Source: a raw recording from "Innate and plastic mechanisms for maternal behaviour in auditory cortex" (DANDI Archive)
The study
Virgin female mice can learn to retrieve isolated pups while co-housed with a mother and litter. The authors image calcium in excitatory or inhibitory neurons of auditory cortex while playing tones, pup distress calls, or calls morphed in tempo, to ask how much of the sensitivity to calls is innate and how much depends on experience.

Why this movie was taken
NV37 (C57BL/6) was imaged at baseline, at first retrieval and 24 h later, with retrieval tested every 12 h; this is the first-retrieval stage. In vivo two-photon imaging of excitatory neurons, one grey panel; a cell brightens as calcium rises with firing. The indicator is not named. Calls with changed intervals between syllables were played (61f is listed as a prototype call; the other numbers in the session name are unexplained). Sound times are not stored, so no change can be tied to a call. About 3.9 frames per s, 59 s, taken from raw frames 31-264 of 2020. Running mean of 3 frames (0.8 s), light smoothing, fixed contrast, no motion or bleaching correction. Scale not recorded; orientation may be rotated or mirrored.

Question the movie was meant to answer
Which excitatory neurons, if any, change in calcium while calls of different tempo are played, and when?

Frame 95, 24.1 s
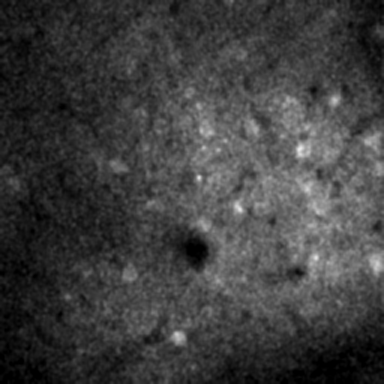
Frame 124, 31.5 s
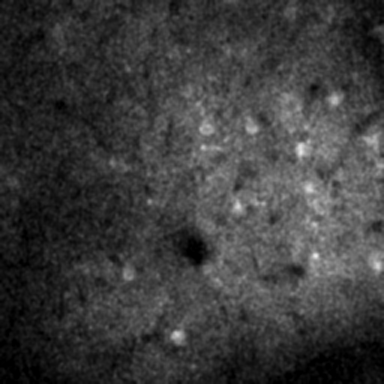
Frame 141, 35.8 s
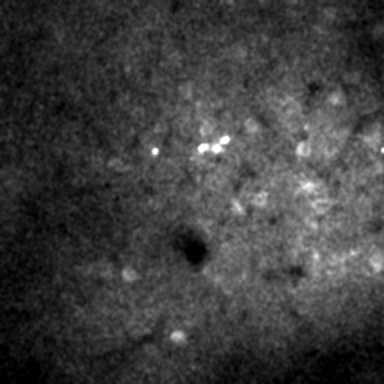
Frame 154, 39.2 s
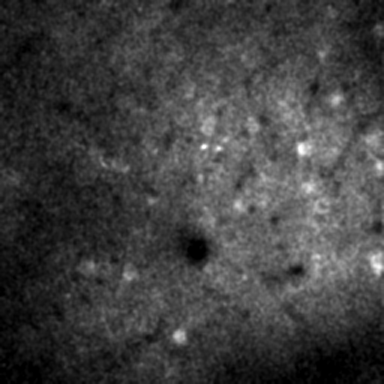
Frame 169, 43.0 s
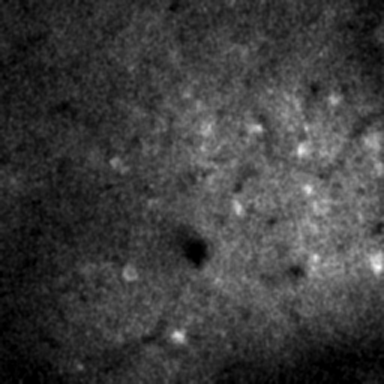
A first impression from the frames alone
A beaded process loads for about four seconds and takes about seven to recover. A faint thread at 31.5 s becomes discrete beads by 33.8 s, saturates by about 35 s and is lost near 43 s. Other thin processes here usually rise and fall within about one or two seconds, and small compartments normally clear calcium quickly. The beads rise and fall together while the soma above stays steady. Inference: this could be a prolonged spike train in one axon, a dendritic plateau or calcium release from stores, an unhealthy varicose process, or a fibre overloaded with indicator. This is the slowest compartment-restricted event I noticed in the excerpt.

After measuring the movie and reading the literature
Axon beads brighten together; slowness partly reflects brightness
A short string of tiny beads in mouse auditory cortex lit up together once and took several seconds to fade, but relative to their very high peak they rose and fell at speeds within the range of other small bright events, so a burst of impulses in one nerve fibre is the likeliest, though untested, cause.

The test that would settle the cause, unaveraged traces of each bead or recorded spikes, could not be made; undoing the running mean left only noise. What follows separates what is seen from what is inferred, for one event in one movie.

Seen: a chain of three beads below a quiet ring-shaped soma, and a fourth spot about 50 pixels away, brightened and faded together (r 0.95-0.99). It is not focus drift: 26 of 26 neighbouring structures stayed steady, and two of the beads were already faintly in view, here and in a second recording of the same field. It is not a scan-row fault.

The reader's timing needs correcting. The 'thread' at 31.5 s is largely the resting image of the beads; the ramp starts near 32.5-32.8 s and peaks near 35.2 s. The plateau is display clipping. The beads stay above noise for 4-8 s, the longest of about 520 small events in six movies. But they are also exceptionally bright. Relative to their own fitted peaks they fall to half in 0.9-1.65 s; 1-9 of 53 other bright small events are at least as slow, and 5-10 of 53 are as slow to quarter height. The beads are therefore at the slow end of the ordinary range, not outside it. Fitted peaks depend on clipped pixels and are uncertain by tens of per cent.

Inferred: a spike train in one thin axon, read out at its swellings. Summed, unequal, bead-restricted signals are expected of boutons (PMC6664352). A modelled burst of 2-2.56 s with ordinary decay would stay visible for 6.1-7.9 s.

Against this reading: the ramp accelerates, which a constant burst does not predict; models with constant and accelerating drive fit about equally and both run to the 4 s limit, so the length of the train is open; the decay exceeds the median of other very bright events, 1.17 s; and bead A outlasts its neighbours. A local dendritic event remains the main rival. Store release or an unhealthy fibre is less likely.

The event did not recur at these spots in 59 s of the one recording that could test it; most raw frames were unavailable. Sound times are missing, so no link to calls can be drawn. The source paper could not be opened. This is a strong but probably ordinary axonal event.

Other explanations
Local dendritic regenerative event or plateau: about 15%. Separate beads without a lit shaft favour an axon, but a thin beaded dendrite is not excluded. No test available.
Store release or slow clearance: about 6%. Its main support falls since 5-10 of 53 other events take as long to reach quarter height; the acceleration and bead A's tail keep it open.
Unhealthy or over-filled varicose fibre: about 6%. Beads are faint at rest and return to baseline.
Z-drift: about 2%. 26 of 26 neighbouring structures stayed within -1.25 to +0.73 z; r with lateral shift 0.00 and 0.02; A and B were already in plane.
Scan-row artefact: about 1%. A, B, S and an edge spot (149,383) share nearly the same rows, but the rest of those rows is flat (z -0.55) and C is 7-8 px away.
A cell 50-60 px away (about 200,262) fires abruptly at frame 135, after the ramp began, so it is not the obvious parent; it may mark shared activity near 34 s, together with the edge spot, which also rises at frame 135.

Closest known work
Nearest, PMC6664352 (opened at passages): bouton calcium follows spikes, is larger at terminals than along the axon, grades with stimulation (1 versus 16 pulses), varies more than tenfold across boutons of one neuron, and responses overlap when spikes come fast. Same: bead-restricted, summed, unequal signals. Left as new: one instance of a multi-second, accelerating event without a known stimulus time; no new principle.
PMC5614559 (opened at passages): thalamic boutons in mouse auditory cortex with GCaMP6m. Differs: labelled thalamic axons, tones, anaesthesia.
PMC8060029 (opened at passages): somatic GCaMP6 versus spike number. Differs: somata.
PMC13543906 (opened at passages): cholinergic varicosities in frontal cortex, pinch stimulation. Differs: labelled population and stimulus.
PMC12488484, PMC5792425: search abstracts only, not opened.

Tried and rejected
Focus or motion artefact, scan-row artefact and repeated frames (frame differences 5.2-5.9 grey levels in frames 115-175, none near zero) were rejected. Could processing have made it? The 3-frame mean blurs by 0.8 s and could turn steps into a ramp, but cannot make a 6-8 s event. Single-plane imaging cannot show whether the beads join out of plane. Display clipping makes the false plateau and enlarges the beads. Excerpting 234 of 2,020 raw frames hides repeats, so 'single event' holds only for this clip and 59 s of one other.
The first bead positions were wrong and replaced. Step recovery was too noisy. The burst model could not choose between constant and accelerating drive. Correlation-map peaks outside the beads and the nearby cell were not interpreted. A bright spot in rec_15980964 at (152,197), about (156,194) after alignment, is not A-C; a brief spot lies close by in the main movie at frame 143.

